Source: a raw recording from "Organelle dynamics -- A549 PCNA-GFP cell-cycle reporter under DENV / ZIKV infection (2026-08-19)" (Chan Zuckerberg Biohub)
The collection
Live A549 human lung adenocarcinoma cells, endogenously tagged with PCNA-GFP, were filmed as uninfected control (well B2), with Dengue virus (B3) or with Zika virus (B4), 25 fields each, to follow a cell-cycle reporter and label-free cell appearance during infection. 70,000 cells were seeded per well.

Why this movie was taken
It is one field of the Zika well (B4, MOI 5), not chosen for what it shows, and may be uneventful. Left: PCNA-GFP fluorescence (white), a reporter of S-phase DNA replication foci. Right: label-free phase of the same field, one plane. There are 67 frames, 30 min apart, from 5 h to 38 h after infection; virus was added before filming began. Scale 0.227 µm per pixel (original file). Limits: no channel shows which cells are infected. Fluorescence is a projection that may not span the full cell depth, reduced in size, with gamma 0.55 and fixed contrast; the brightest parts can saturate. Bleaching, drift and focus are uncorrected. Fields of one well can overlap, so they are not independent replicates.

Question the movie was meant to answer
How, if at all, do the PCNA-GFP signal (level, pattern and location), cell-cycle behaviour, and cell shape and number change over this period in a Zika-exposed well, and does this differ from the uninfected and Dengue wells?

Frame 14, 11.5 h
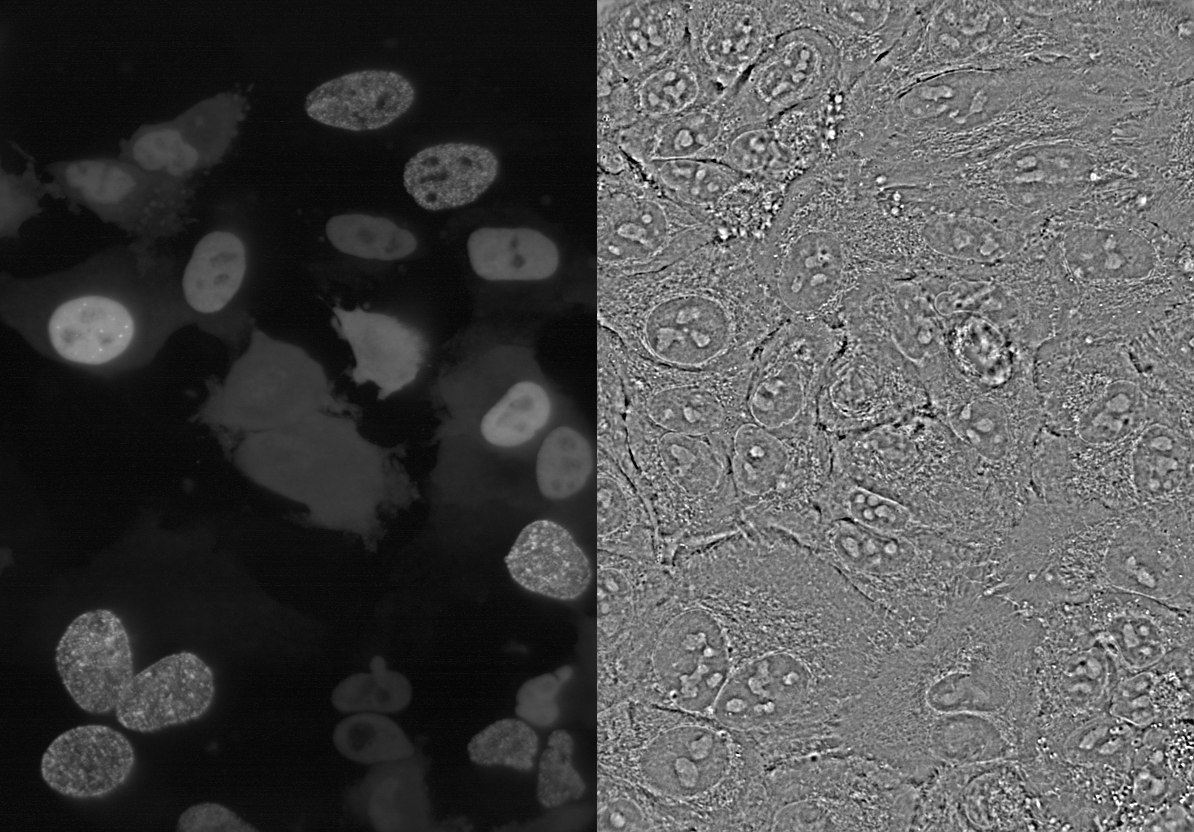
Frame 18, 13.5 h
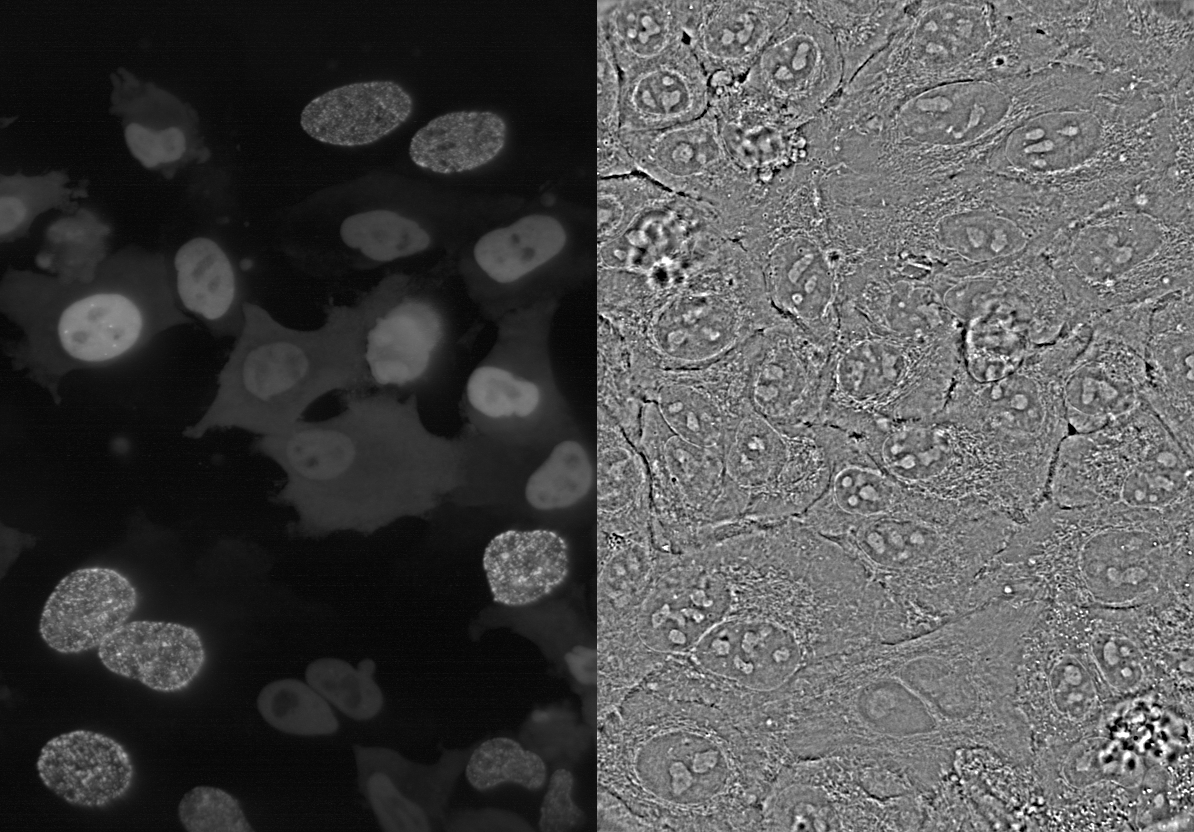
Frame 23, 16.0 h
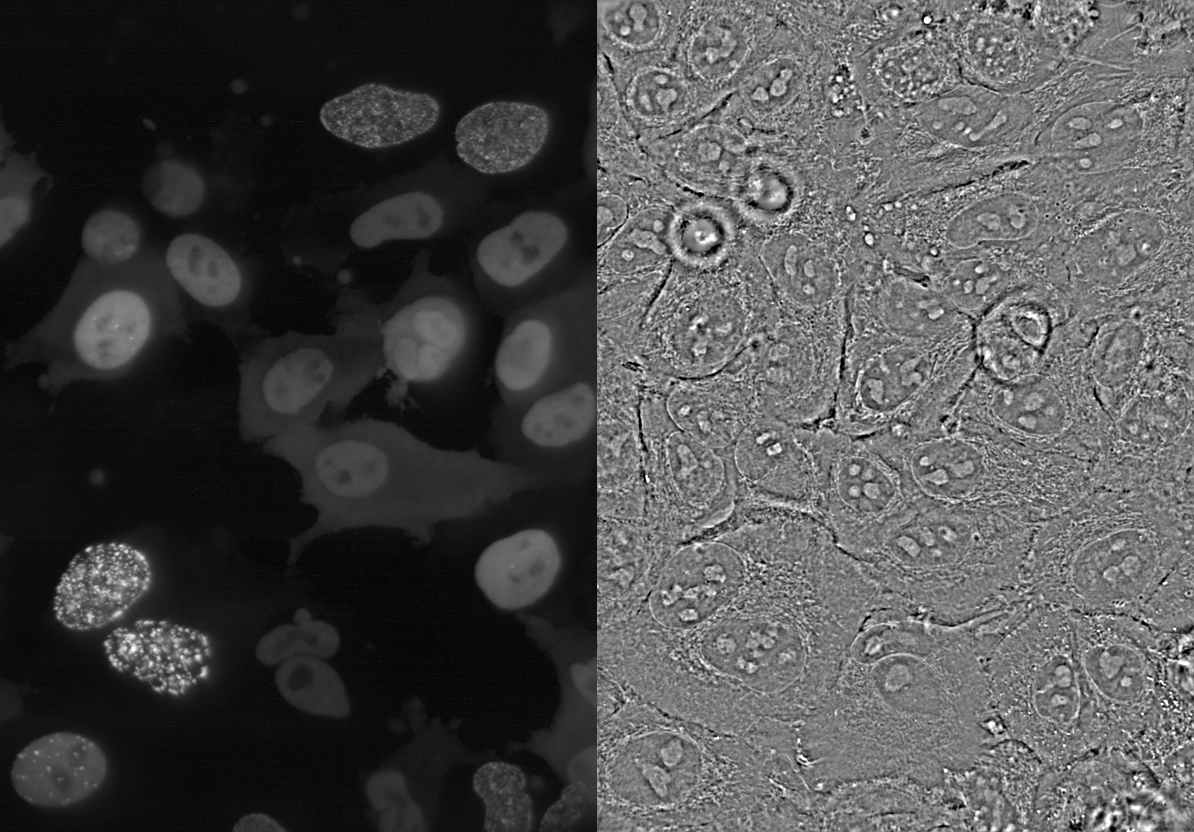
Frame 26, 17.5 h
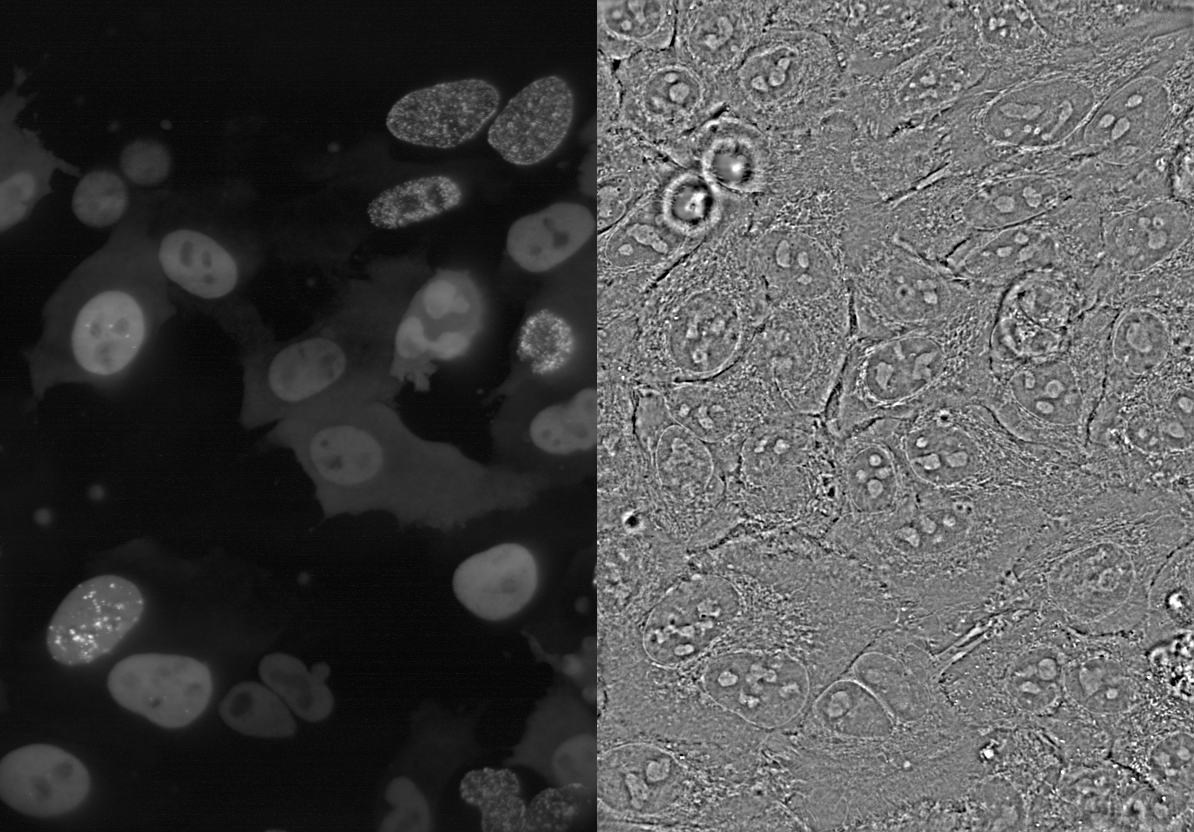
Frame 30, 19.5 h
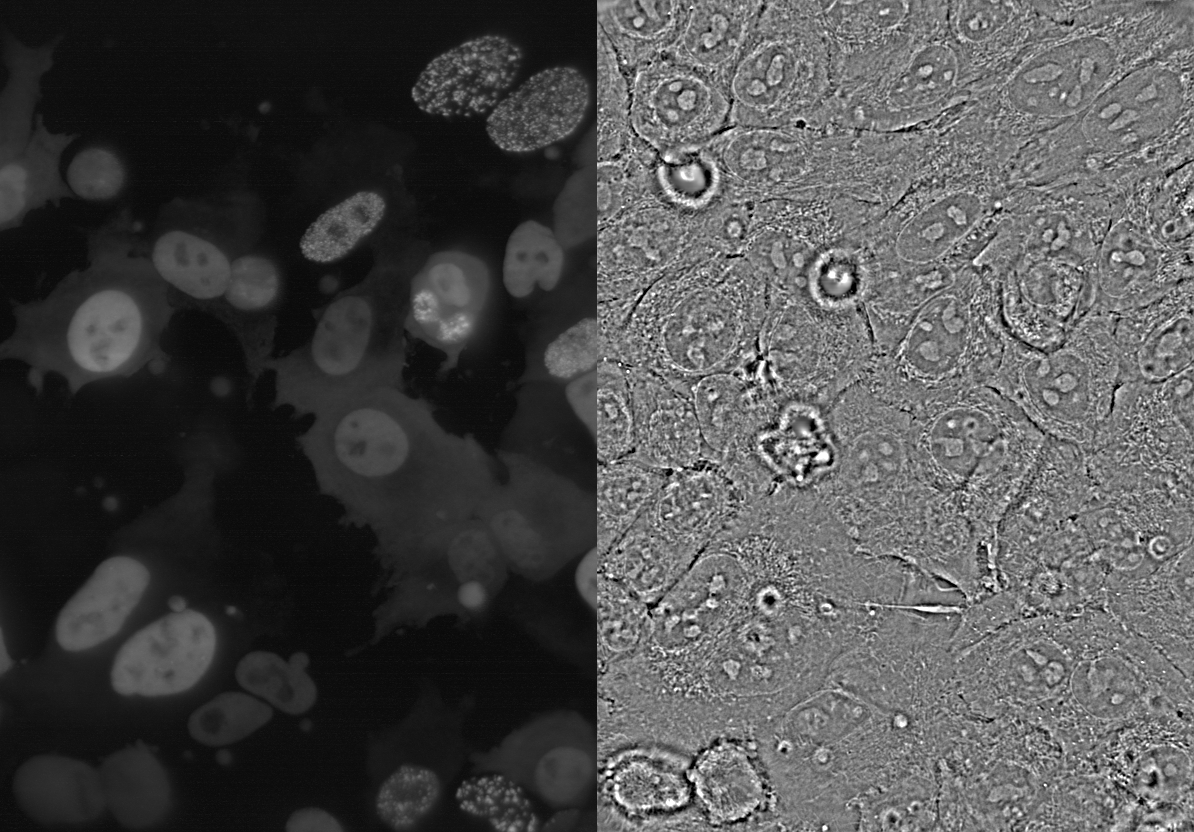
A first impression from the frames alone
Post-replicative cell holds for over 26 h while PCNA shifts from nucleus to cytoplasm without mitosis. Other followed cells spent about 1-3.5 h between losing foci and entering mitosis. This one stays smooth and undivided to the end. Its cytoplasm, nearly invisible at 11.5 h, is clearly outlined by PCNA from about 21.5 h and bright at 38 h, yet the nuclear edge stays sharp, so this is not envelope breakdown. It survives while many neighbours die. A p21-type G2 exit would explain the arrest, but by itself does not obviously predict redistribution. Reduced import, a leaky envelope, or flattening and thickening of the cell are alternatives.

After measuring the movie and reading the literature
Undivided cell: nucleus loses PCNA, cytoplasm gains it
One cell in a Zika-exposed well stayed undivided for 26.5 hours after copying its DNA while a replication protein (PCNA) dimmed in its nucleus and later brightened in its cytoplasm; two other long-undivided cells, one of them uninfected, kept the protein in the nucleus, so neither the wait nor the virus is shown to be the cause.

First, what could not be tested: infection, DNA content, cyclins, p21 and nuclear import are unmarked, so no cause is shown. The case is one cell.

That cell lost its late-S foci at 11.5 h and did not round or divide up to 38 h. A neighbour smooth by 8.5 h was rounded at 10.5 h. The hold is real. So is the fall in the nucleus/cytoplasm ratio of PCNA, from about 10 to 3.3 at 24.5 h and 2 at 38 h. The nucleus is unsaturated after frame 13, its edge stays sharp, and the overlapping neighbour keeps a dim separate cytoplasm and dies near 37 h, leaving the bright cell intact.

The word "shift" goes too far. By 17 h the nucleus had lost 409k units and the cytoplasm gained 40k; between 24.5 and 38 h the cytoplasm gained about 1,040k while the nucleus lost under 90k, and total signal rose from 1.29M to 2.24M. Protein loss or bleaching early, and synthesis, thickness or focus late, must contribute (inference). The archive's projection may not span the cell, so these integrals are not total protein, and projection could have produced part of the late brightening. It less easily explains a three-fold N/C fall by 24.5 h over nearly unchanged areas.

Comparison cells count against any simple cause. An uninfected cell finished S phase by 8 h and was not seen to divide up to 38 h, partly off the edge after frame 42; its N/C was 17 -> 14 up to 23.5 h. A smooth cell in another Zika field kept N/C 16-26. Both nuclei nevertheless dimmed in median intensity. So the shift appears in 1 of 3 long-held cells, and 1 of 2 in Zika fields. Among nuclei smooth for 8 h or more, N/C fell over two-fold in 0 of 8 control, 2 of 8 Zika-well and 0 of 7 Dengue tracks; the two are this cell and its overlapping neighbour, and control tracks were shorter.

The end state resembles G1: 7 of 7 other smooth control tracks begin at N/C 1.9-3.6. I favour G2 withdrawal into a G1-like undivided state (about 45%), a known route (PMC12316910), with nuclear PCNA known to fall on exit (PMC5464964). Shape or projection is about 22%; viral nucleoporin damage (PMC7354628) about 18%. What is left as new is a single-cell trace, not a Zika effect. Held cells from all wells, with cyclin B1, DNA content, an NLS reporter and viral antigen, would decide. The record reports nothing on this.

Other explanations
1. Viral damage to nuclear pores or import, about 18%. For: Zika well, gradual, sharp envelope; the overlapping neighbour also fell in ring N/C, 10.5 -> 2.9. Against: that ring includes the held cell's cytoplasm, and in hand boxes the neighbour's own cytoplasm was 19, then 11-28 until 33.5 h, reaching 34-42 only from 34.5 h; the held cell in the other Zika field keeps N/C 16-26; infection unmarked. No import test possible.

2. Shape, thickness, focus or projection, about 22% as main cause, likely a contributor. For: nuclear loss and cytoplasmic gain do not match in time or size; total rises 1.29M -> 2.24M after 24.5 h; the projection may not span the cell, and its type is not stated. Against: N/C falls three-fold by 24.5 h with nuclear and cytoplasmic areas nearly unchanged; cytoplasmic area then grows, which retraction does not predict.

3. Separate turnover: nuclear PCNA lost or bleached early, new PCNA held in cytoplasm later, about 10%. Fits the timing; bleaching was not measured.

4. Fusion or overlap with the neighbour, under 5%: a boundary of different brightness persists and the neighbour dies separately.

5. CRM1-type export or envelope leak, under 5%: not testable here.

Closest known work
Nearest: PMC12316910 (opened at passages). DNA damage in G2 makes RPE-1 cells bypass mitosis into a tetraploid G1 through p21. Same: a post-S cell that does not divide. Differs: damage-induced, no virus; the passages read do not describe a PCNA nucleus-to-cytoplasm change. Left as new: only a single-cell trace of falling PCNA N/C during such a hold, in one Zika-exposed A549 cell.

PMC5464964 (opened): endogenous mRuby-PCNA; nuclear PCNA falls over 48 h in quiescence and is lower in G1. Differs: PCNA is lost, not gained in cytoplasm; no virus.

PMC7354628 (opened at passages): Zika and Dengue NS2B3 degrade nucleoporins in Huh-7 by 24 h; some nuclear proteins relocate. Differs: no PCNA passage returned; fixed cells; other line.

PMC5069676 (opened at passages): CRM1-dependent cytosolic PCNA and survival in leukaemia cells. Differs: cell type, no G2 hold, no virus.

PMC9093132 (abstract only): Zika drives neural progenitors into mitosis with DNA damage; opposite direction. PMC5418196 (abstract only): exit from G2 after DNA damage.

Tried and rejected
Rejected as stated: "PCNA shifts from nucleus to cytoplasm" as a conserved transfer; the integrals do not balance in time or amount. Automatic segmentation at frames 61 and 64 merged or cut the nucleus; discarded. Population N/C by texture class did not separate Zika from control: cell-cycle mix, crowding and a coarse texture cut-off dominate. Dengue rings are contaminated by crowding, and its cells with foci also showed low N/C. Fusion, saturation and display were checked and set aside; bleaching and focus were not measured. Whether the overlapping neighbour is a second case could not be settled. Not run: a census of time from end of S phase to mitosis in all wells, and cytoplasm of the control held cell after 23.5 h (off the frame edge).

